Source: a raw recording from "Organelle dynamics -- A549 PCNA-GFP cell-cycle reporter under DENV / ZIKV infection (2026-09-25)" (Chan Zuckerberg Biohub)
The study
Live A549 human lung adenocarcinoma cells, endogenously tagged with PCNA-GFP (a cell-cycle reporter that marks DNA replication foci in S phase), were left uninfected or infected with dengue or Zika virus at MOI 5 and imaged in 3D on a combined label-free and light-sheet microscope. Each condition has one well of 33 fields; 70,000 cells were seeded per well.

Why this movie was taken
It is one field of the dengue well (C3), part of a collection for comparing organelle and cell-cycle dynamics across conditions; nobody chose it for what it shows. Left panel: PCNA-GFP fluorescence (white), gamma 0.55, fixed contrast; the brightest parts can saturate. Right panel: label-free phase of the same field, one plane. 91 frames, 30 min apart, from 3 h to 48 h after infection; 0.227 µm per pixel. The fluorescence is a projection that may not span the full cell depth. Bleaching, drift and focus are not corrected. No channel reports which cells are infected. Fields of one well can overlap, so they are not independent replicates.

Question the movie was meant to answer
How, if at all, do the PCNA signal, cell division and the shape and number of cells change over time in a dengue-exposed culture?

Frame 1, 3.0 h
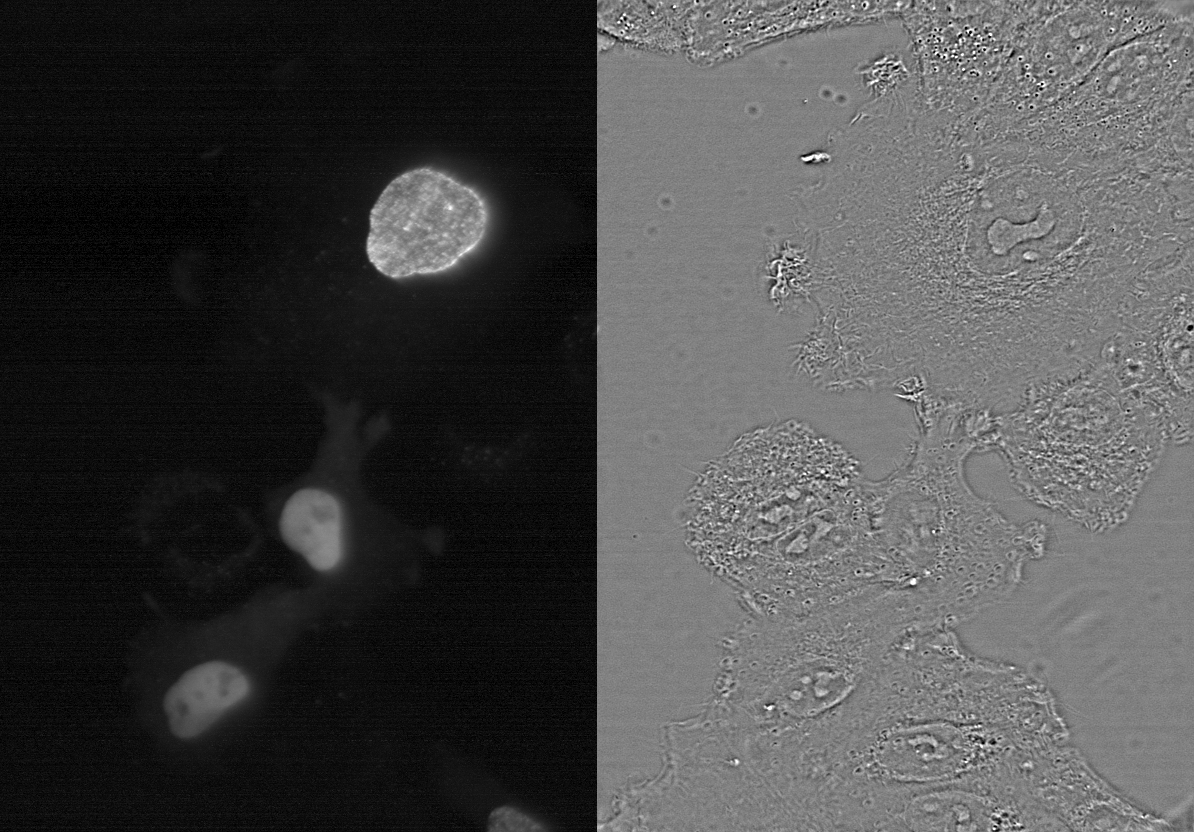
These are A549 lung carcinoma cells, spread on a substrate and still able to cycle. PCNA is the sliding clamp that holds DNA polymerases on the template. It is diffuse in the nucleus in G1 and G2, and gathers at replication sites during S phase, with patterns that shift as early and then late-replicating chromatin is copied. Dengue, an RNA virus, copies its genome on remodelled ER membranes in the cytoplasm, so any effect on PCNA or division would be indirect. The movie asks whether exposed cells keep replicating, dividing and surviving.

At 3 h, infection is probably still at entry and early translation, and nothing here shows which cells carry virus. The large, very flat upper cell is probably in S phase: PCNA is bright, finely textured and concentrated at the nuclear rim with a few foci, which suggests mid-to-late replication of peripheral heterochromatin. Two smaller nuclei below hold smooth PCNA excluded from nucleoli, fitting G1 or G2, with a fainter cytoplasmic pool. A partly visible nucleus at the lower edge looks textured. Several neighbours with clear nuclei and nucleoli in phase show almost no PCNA, perhaps because they are untagged or express little. The cells are adherent, with ruffled edges bordering open substrate, and none is visibly rounded for mitosis or dying.

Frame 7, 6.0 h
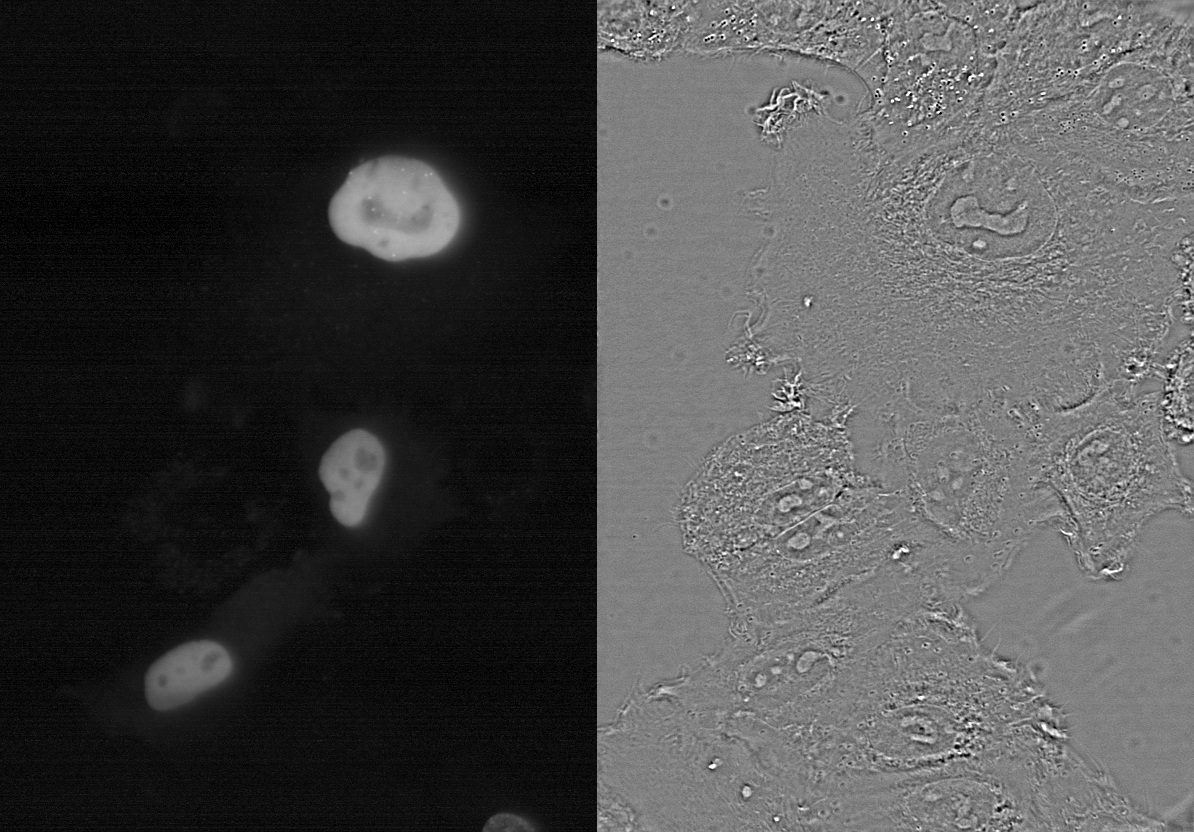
The large upper cell finishes copying its DNA and enters G2, which supports the earlier S-phase reading. PCNA first lies in fine texture and along the nuclear rim, then gathers into coarser foci by 4.5 to 5 h. At 5.5 h only scattered, large foci remain, the pattern expected when the last heterochromatin is replicating. By 6 h nearly all PCNA is diffuse and excluded from the long nucleolus, with only a few small dots left. The clamps have probably been unloaded as the last forks finished, releasing PCNA into the nucleoplasm. The final switch took at most about 30 min, so any dengue exposure has not blocked S-phase completion here.

The two smaller nuclei keep smooth PCNA, so neither shows S-phase entry. The middle cell withdraws its upward extension and spreads, while its neighbours close the gap beside it. At the right edge a low-PCNA cell probably divides: the region is flat at 4.5 h, two rounded bodies on retraction fibres lie there at 5 h, and both are respreading with blebbing margins by 5.5 h. Both are cut by the field edge, so chromosomes cannot be followed.

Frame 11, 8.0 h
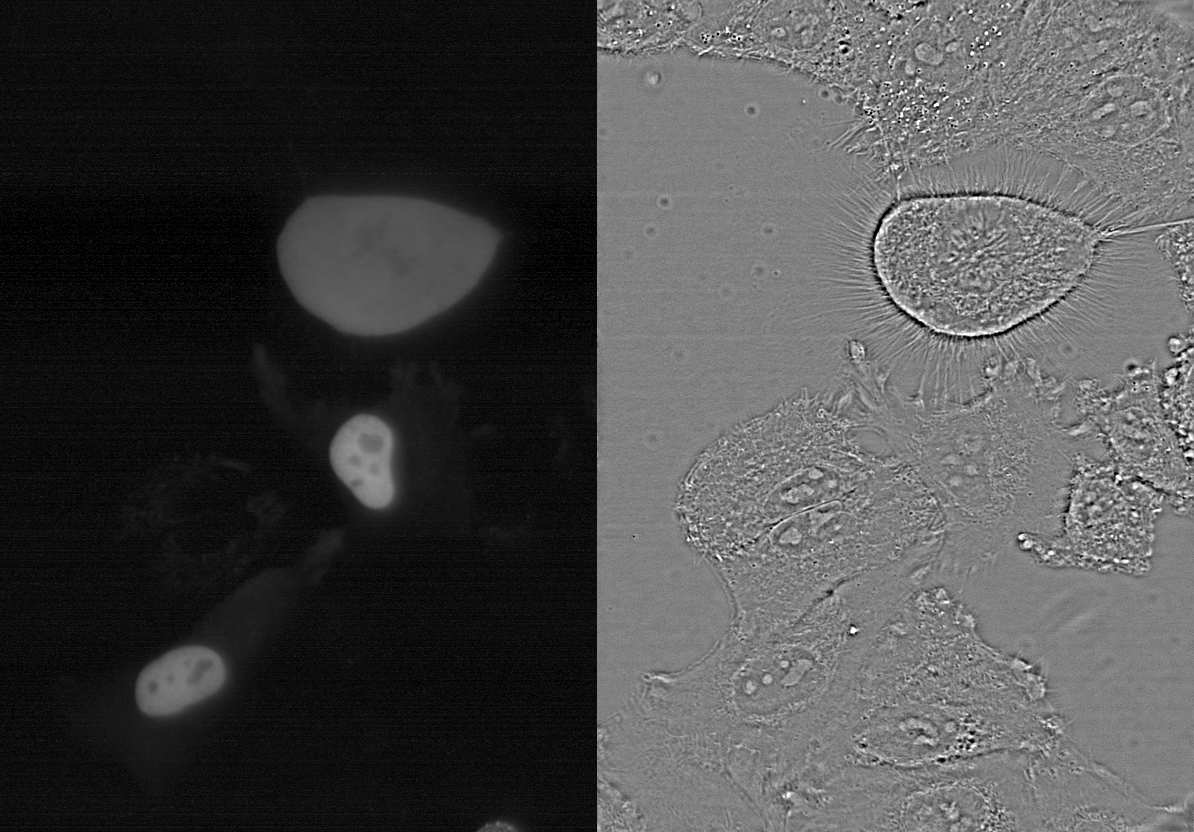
The large upper cell goes from G2 into mitosis. Its last small PCNA dots, still present at 6.5 h, are gone by 7 h, so G2 lasted only about 0.5 to 1.5 h. Between 7.5 and 8 h the nuclear envelope breaks down: PCNA floods the whole cell and dims as it dilutes, leaving only faint gaps where condensed chromosomes probably exclude it. The nucleolus has disappeared, and a radial array of chromosomes in phase suggests prometaphase. The cell has pulled in its broad sheet and rounded, held by many retraction fibres that keep it anchored and can help orient the spindle.

A low-PCNA neighbour completes division: flat at 6 h, rounded at 6.5 h, two daughters at 7 h, respreading by 8 h. Exposure has therefore not stopped mitotic entry or division here, though neither cell's infection status is known. The middle cell extends protrusions toward the vacated substrate; both smaller nuclei keep smooth PCNA.

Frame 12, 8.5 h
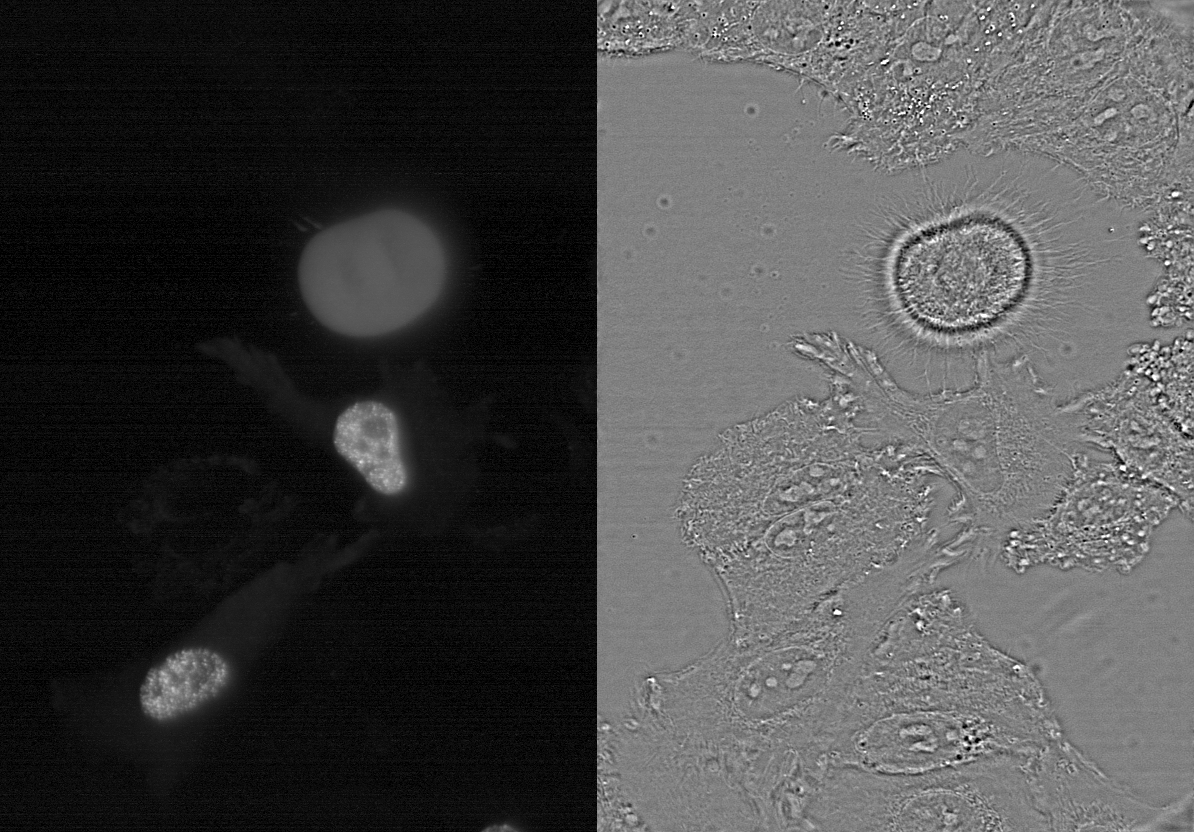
Both smaller PCNA-bright cells enter S phase within the same half hour. Their smooth nuclear PCNA becomes many fine foci spread through the nucleoplasm but absent from the nucleoli, the pattern of early-replicating euchromatin as clamps are loaded at newly fired origins. Nucleolar edges were already crisp at 8 h, so a focus change is unlikely to explain it. This settles my earlier G1-or-G2 uncertainty: both were in G1. Such close timing suggests they may be sisters from one division, though that division was not seen and chance is possible. Dengue exposure has not prevented the G1/S transition in these cells; their infection status is unknown.

The large mitotic cell rounds further, pulling in its pointed end while retraction fibres still anchor it. Two parallel bands with less PCNA now lie apart across the cell, where a single irregular gap lay at 8 h. They are most likely the two separated chromosome sets, so the cell is probably in anaphase, though no furrow is visible yet. The middle cell lengthens its ruffled protrusion into open substrate, so it migrates while starting replication.

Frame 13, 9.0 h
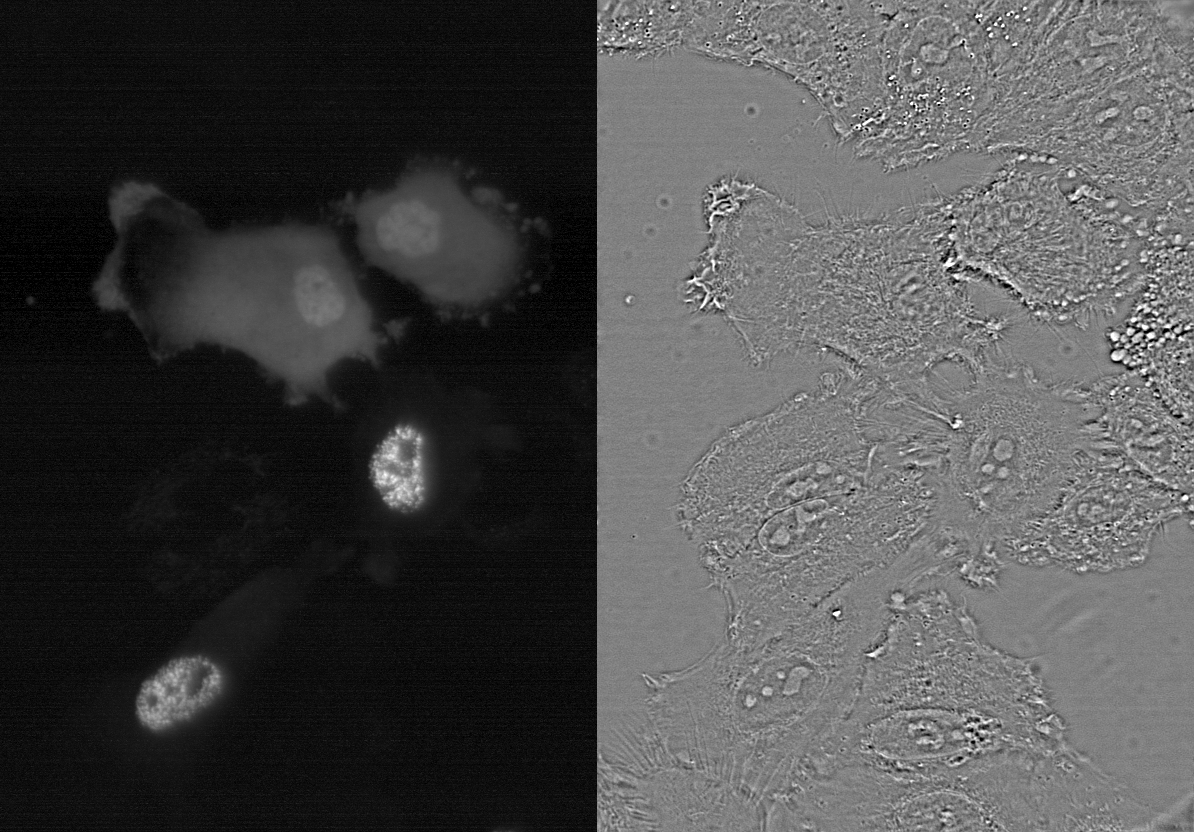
The large mitotic cell has divided into two daughters. With chromosomes apparently separating at 8.5 h, cytokinesis and nuclear-envelope reassembly took about 30 min or less. Each daughter has a small, lobed nucleus with PCNA only modestly above the cytoplasm, as expected when nuclear import has just resumed and chromatin is still decondensing. Both are already flattening. The left one has thrown out a broad lamella away from its sister, with PCNA-rich ruffles at the edge and a thin sheet behind that holds little of the cytoplasmic pool. The right one spreads against the upper neighbours with small blebs at its margin. Whether a midbody still links them is unclear.

In both S-phase cells, replication foci become brighter and denser as more PCNA loads onto chromatin, confirming early S phase. The middle cell has withdrawn its long protrusion, perhaps after meeting the spreading daughter.

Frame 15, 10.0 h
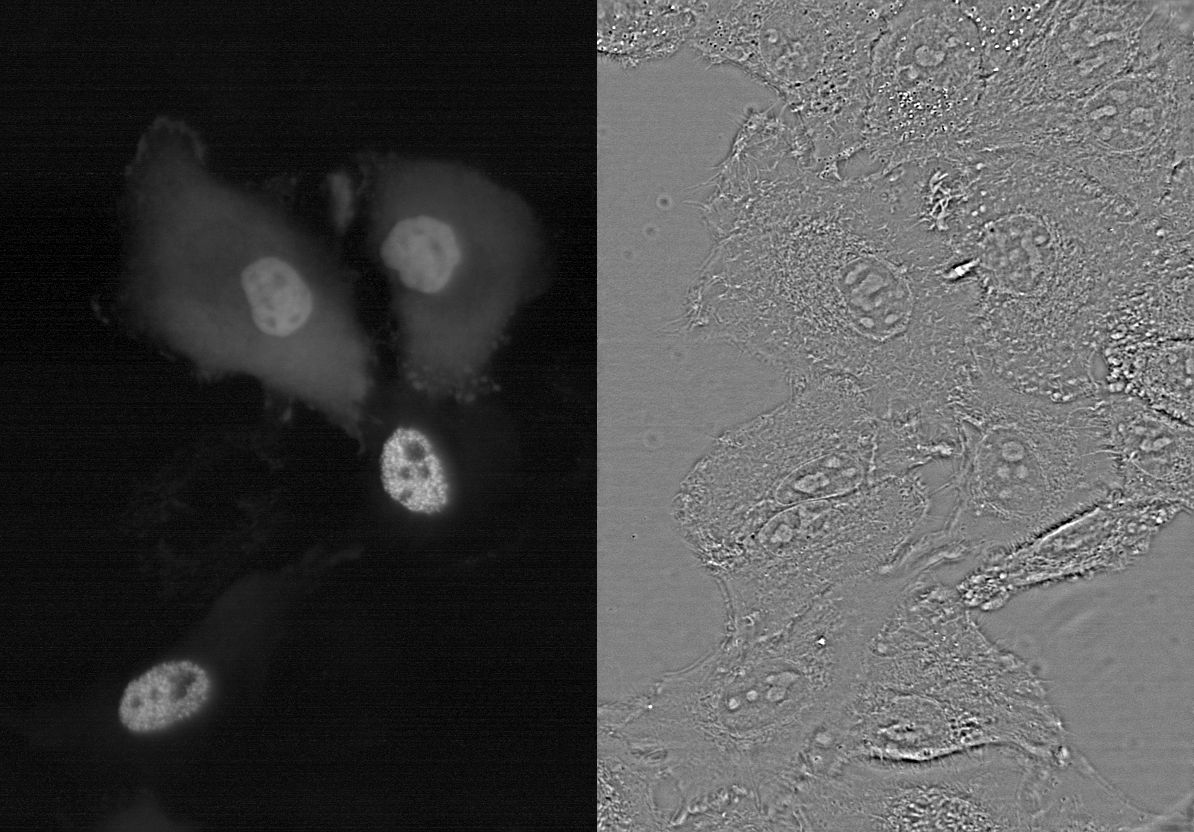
The two daughters are rebuilding interphase nuclei and have probably entered G1. From 9 to 10 h their nuclei enlarge and round out from the lobed post-mitotic form, and PCNA rises clearly above the cytoplasm as import continues and chromatin decondenses. Dark gaps in the PCNA sharpen, most clearly in the left daughter, where phase shows matching nucleoli, so ribosome production is probably restarting. PCNA stays smooth, with no replication foci. Both cells keep spreading; the left one turns its leading edge toward the upper neighbours, closing the gap, and cytoplasm refills its formerly thin lamella. A compact refractile body between the daughters at 9.5 and 10 h is probably the midbody, though whether abscission is complete cannot be told.

The two S-phase nuclei still hold dense foci, now finer and more even around sharp nucleolar gaps, consistent with continuing early S phase. A low-PCNA neighbour to the right contracts into a narrow spindle shape but keeps its nucleus, so this looks like edge retraction rather than mitosis.

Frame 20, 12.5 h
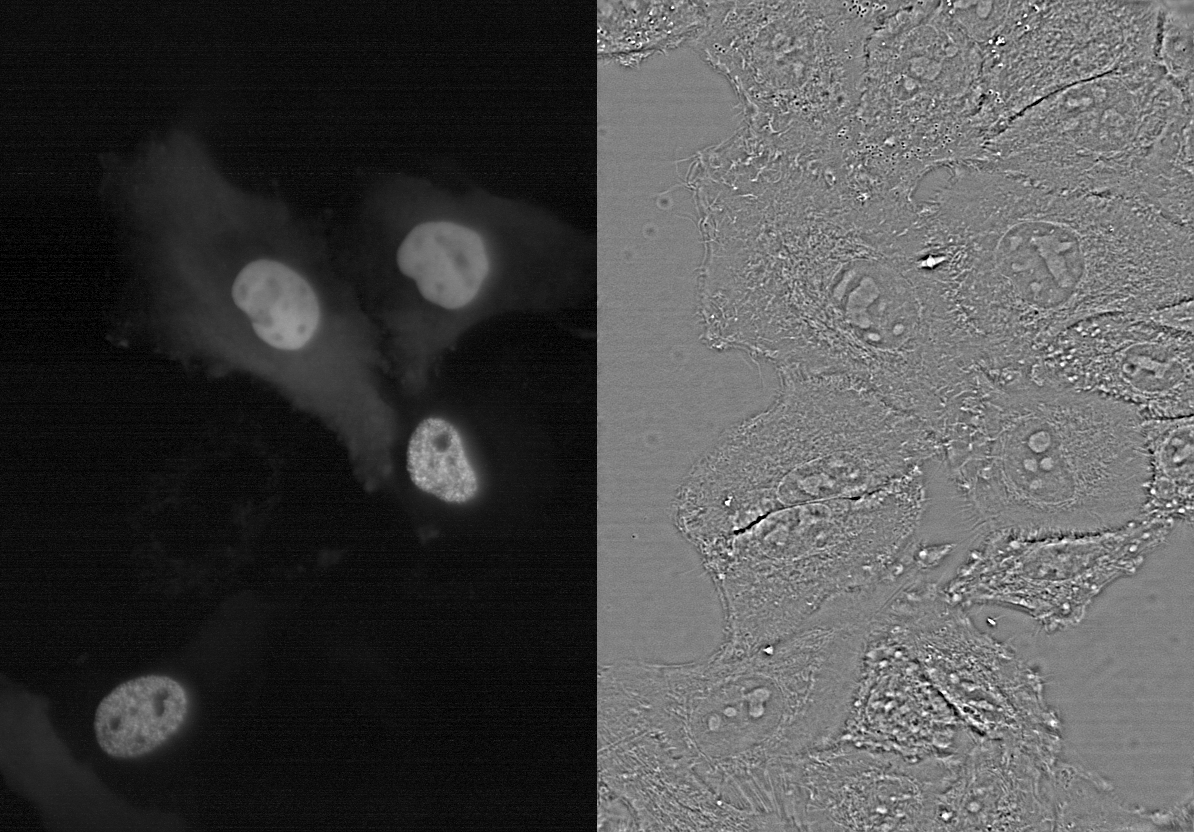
Two more low-PCNA cells go through mitosis here, so division continues in this exposed culture. At 10.5 h a cell cut by the lower edge has rounded into two blebbing lobes, probably cytokinesis, and is flat again by 11 h. Its upper neighbour, flat at 10.5 h, is rounded, elongated and blebbing on retraction fibres at 11 h; by 12 to 12.5 h a sharp boundary separates what are probably two respreading daughters.

The PCNA-bright daughters progress through G1. Their nuclei keep enlarging and brightening while the cytoplasm dims, consistent with continued PCNA import and thinning as the cells spread; neither shows replication foci. The right daughter extends away from its sister, and the refractile body, probably a midbody or its remnant, stays between them.

Both S-phase nuclei still carry many foci after about 4 h, without the rim pattern of later S phase. Another PCNA-positive cell spreads in past the lower-left one, its nucleus still outside the field. The narrow cell at right respreads without dividing, supporting edge retraction rather than mitosis.

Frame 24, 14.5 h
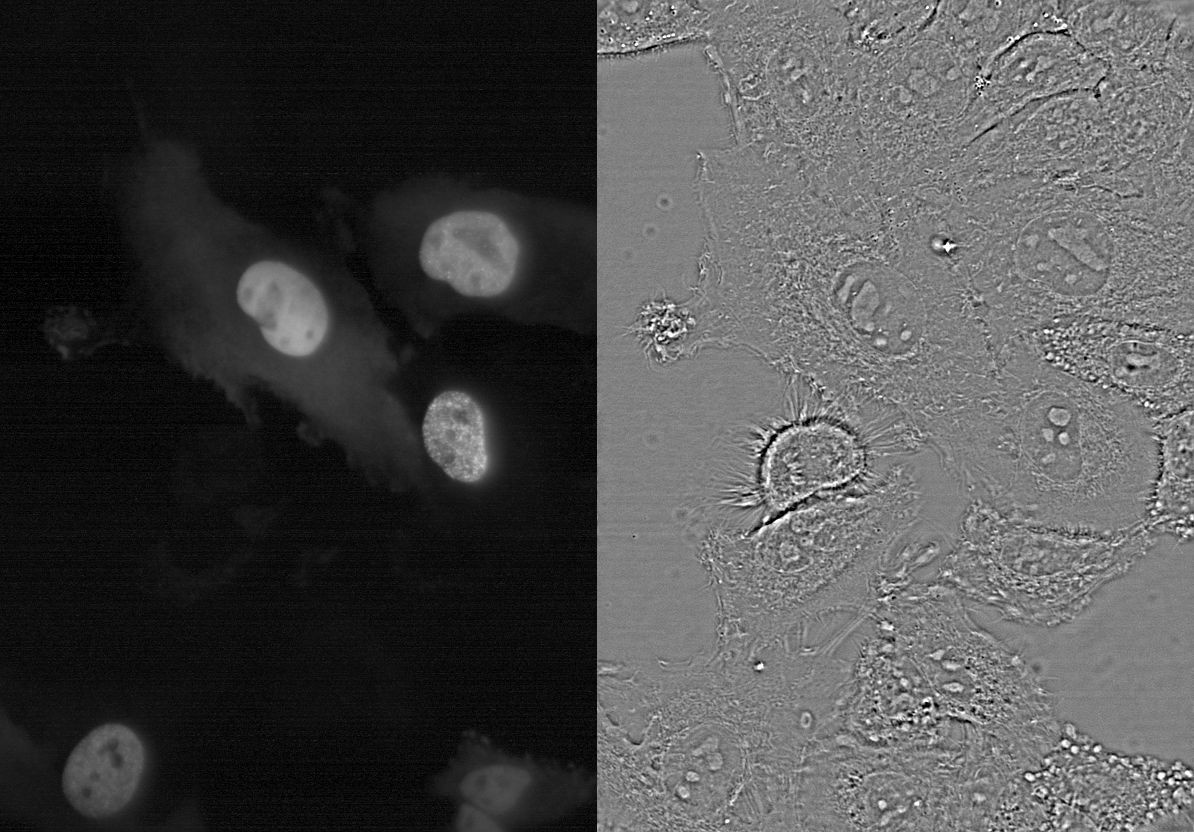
The two S-phase cells are drifting out of step. The middle cell's replication foci become coarser and gather along part of the nuclear rim by 14.5 h, suggesting a move toward mid S phase. The lower-left cell's foci lose contrast from 13.5 h while its nucleoli stay distinct; a late-S pattern is absent, so replication ending is unproven and slight defocus could contribute. Of the two daughters, the left keeps smooth PCNA, while the right turns faintly granular at 14.5 h, possibly the start of S phase.

Division continues. At the upper right, two neighbouring low-PCNA cells separate their chromosomes in turn: two plates with a boundary forming between them at 13 h, then a clear anaphase at 14 h, both flat soon after. Near the open substrate, one cell of a closely apposed pair rounds up on radial retraction fibres within 30 min, from either mitotic entry or contraction. A PCNA-positive cell moves in at the lower right and has probably just divided: its margin is covered in blebs, its nucleus at 13.5 h is barely brighter than its cytoplasm, and a second nucleus, cut by the field edge, lies against it by 14 h. The left daughter's edge bears a tethered, ruffled, PCNA-containing body, probably a retracting protrusion.

